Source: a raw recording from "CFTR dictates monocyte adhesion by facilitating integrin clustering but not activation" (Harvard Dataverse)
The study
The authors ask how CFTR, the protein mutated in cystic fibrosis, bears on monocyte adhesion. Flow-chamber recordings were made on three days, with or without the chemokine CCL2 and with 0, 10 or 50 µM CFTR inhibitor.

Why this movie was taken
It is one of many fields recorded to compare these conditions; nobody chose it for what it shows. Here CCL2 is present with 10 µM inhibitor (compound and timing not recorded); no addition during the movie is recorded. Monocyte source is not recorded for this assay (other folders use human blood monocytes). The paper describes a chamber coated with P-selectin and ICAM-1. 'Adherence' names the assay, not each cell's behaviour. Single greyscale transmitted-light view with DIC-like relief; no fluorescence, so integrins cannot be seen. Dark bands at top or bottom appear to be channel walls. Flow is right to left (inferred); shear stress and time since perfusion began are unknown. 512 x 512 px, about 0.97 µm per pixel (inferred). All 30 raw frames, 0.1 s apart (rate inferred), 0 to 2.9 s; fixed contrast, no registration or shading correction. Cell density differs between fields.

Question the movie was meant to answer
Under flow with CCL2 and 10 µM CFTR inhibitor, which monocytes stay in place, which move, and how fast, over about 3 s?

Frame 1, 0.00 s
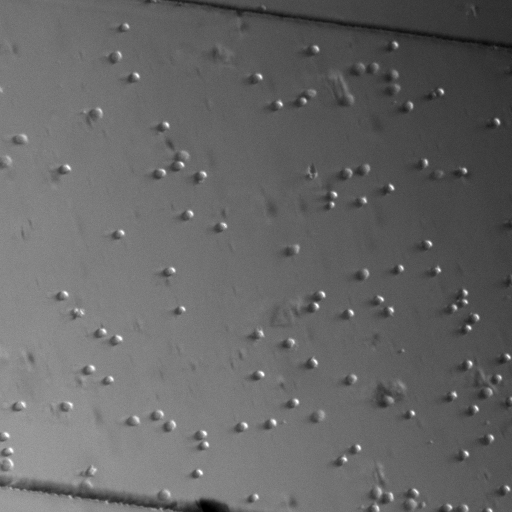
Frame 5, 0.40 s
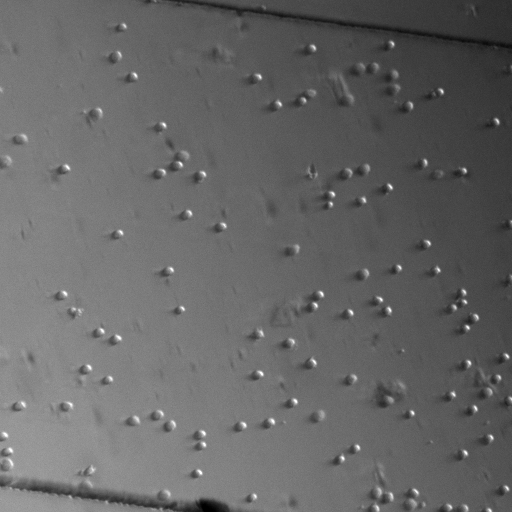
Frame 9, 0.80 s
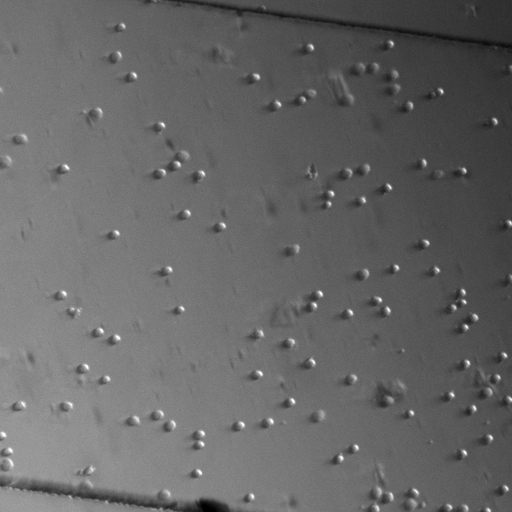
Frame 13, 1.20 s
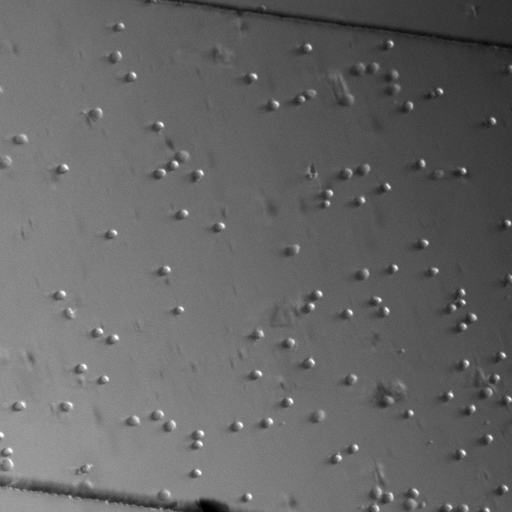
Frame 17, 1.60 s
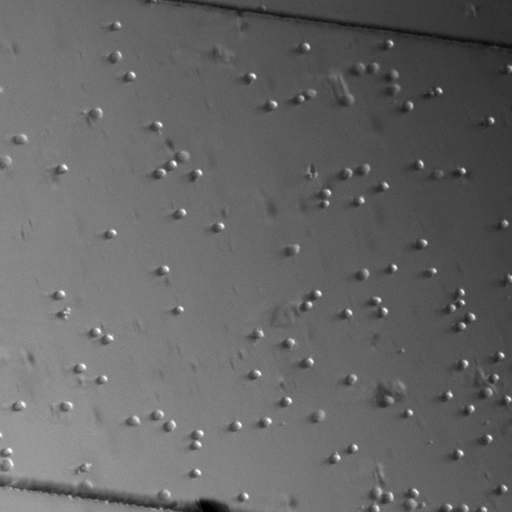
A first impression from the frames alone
One cell of a rolling pair seems to go from rolling to stopped within the movie. Seen: reading positions by eye from the close-ups, the lower cell creeps several micrometres downstream over about the first 1.6 s. It then shows almost no net travel to 2.90 s, while its upper neighbour, a cell diameter away, keeps moving and goes from slightly upstream of it to slightly downstream. The notes treat rolling and holding as two fixed groups and report no transition. Established: chemokine-triggered arrest appears as a roller stopping while its neighbours keep moving under the same flow. Inference: this may be integrin-mediated arrest with inhibitor present, a long selectin pause, or capture on a surface irregularity. The stop lasts only about 1.3 s, so permanence is unknown.

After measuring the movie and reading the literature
A rolling cell slows but does not stop
One of two neighbouring white blood cells rolling under flow abruptly slows about four-fold but keeps creeping forward, and similar slow-downs occur in recordings without the chemokine, so arrest is not shown and ordinary uneven rolling is the likelier reading.

Untested first: nothing here blocks integrins, removes ICAM-1 or follows the cell past 2.9 s. Cause and permanence are therefore unknown.

Monocytes rolling on P-selectin can be switched to firm arrest by a chemokine acting through integrins (established). The first reader thought one of two side-by-side rollers made that switch here.

The two cells do diverge. The lower cell has a clear break at 1.3 s, from 3.80 to 0.92 px/s (about 0.97 um per pixel, inferred), while its neighbour goes on at about 4 px/s and overtakes it. Debris and resting cells beside them stay put, field-wide roller speed shows no step, and the frames are raw, so drift, a flow drop or averaging did not make it.

But it does not stop. From 1.6 to 2.9 s it advances 1.02 px, more than any window of that length in 41 resting cells (maximum 0.265 px). The creep is uneven. Two spells of 0.4 s, including the last, lie within the resting cells' range; most of the advance falls between them. The reader's refutation, advance above the jitter of holding cells, is met over the whole interval.

Slow-downs are not confined to chemokine. By one rule, 7 of 73 fast rollers in three CCL2 plus inhibitor fields slowed to under 0.3 of their speed, against 45 of 545 in two vehicle fields (p = 0.66; clean fits 2/30 and 15/256). In vehicle, speed-ups were as common (60 against 45), and one nearly still cell was watched setting off. A strict stop test that caught 40 of 44 simulated arrests found none in 52 rollers here.

Several results go the other way. With inhibitor alone, slow-downs outnumber speed-ups 18 to 4 (p = 0.004), in a single field, so balanced switching is shown only in vehicle. Counts change with the threshold; at 0.2 this cell is not counted. Both clean slow-downs in this movie have a neighbour about a cell diameter away. That link is weak here (2/7 against 0/17, p = 0.076) and absent in the vehicle and inhibitor-alone fields, but contact cannot be excluded for this pair.

The best reading, about 75%, is ordinary irregular rolling; fluctuating bonds are inferred. The nearest paper opened, PMC1839892, describes jerky stop-and-go rolling, though its quoted mean pauses (0.1-0.16 s, neutrophils) are shorter. Nothing is left as established new. The record does not mention such transitions, and the full paper was not accessible. Longer recordings would be needed to call an arrest.

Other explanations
1. Contact or flow shielding between neighbours (about 10%, raised). For: both clean slow-downs in main, (332,204) and (469,327), have a cell within 10.1 and 10.8 px; 2/7 with a near neighbour versus 0/17 isolated, p = 0.076. Against: all fits in main 2/15 versus 2/37, p = 0.57; no association in either vehicle field or inhibitor alone (19/213 vs 10/110; 6/107 vs 10/115; 8/38 vs 10/76). Not excluded for this pair.
2. Onset of integrin-mediated arrest or slow rolling with inhibitor present (about 8%). For: clear break, CCL2 present, near-still at the end. Against: 1.02 px residual advance; slow-downs without CCL2. Integrins not imaged.
3. Invisible ligand patch or floor irregularity (about 5%). Nothing fixed is visible at the site, but a ligand patch would not show.
4. Tracking artefact of a rotating bright spot (about 2%). Bright and dark sides agree.

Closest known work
Nearest opened: PMC1839892 (by keyword), a modelling paper reviewing in vitro data. Same: leukocyte rolling is 'irregular, jerky stop-and-go' with highly fluctuating velocities; covers monocytes on P-selectin with or without chemokine, and cites arrest within a few seconds on P-selectin + VCAM-1 with GRO-alpha. Differs: other integrin ligand and chemokine; quoted mean pauses are 0.1-0.16 s (neutrophils), shorter than the slow spell here. Left as new: nothing established; only one example at this condition.
PMC13685610 (opened by keyword): same group; rolling to firm adhesion via integrin clustering. Differs: no single-cell pause trace in the passages read.
PMC3983478, Arrest Chemokines (not opened): general review.
PMC2787012 (not opened): simulated motion of selectin-tethered microspheres.

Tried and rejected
- NCC tracking printed nothing; replaced by centroids.
- Fixed midpoint comparison: main 2 slow-downs and 1 speed-up of 52; replaced by a free break.
- My earlier claim that the other clean slow-down argues against neighbour effects is withdrawn: that cell also has a close neighbour. Pooled tests do not support a general neighbour effect.
- A field-wide flow drop as cause: no step at 1.3 s in median roller speed.
- One vehicle track passing the full-stop test (NA field 6, near (256,224)) lies in a cluster of three close cells; ambiguous, so not used.
- Inhibitor-alone excess of slow-downs (18 versus 4): a single field; not interpreted.
- Full paper and figures unreachable.

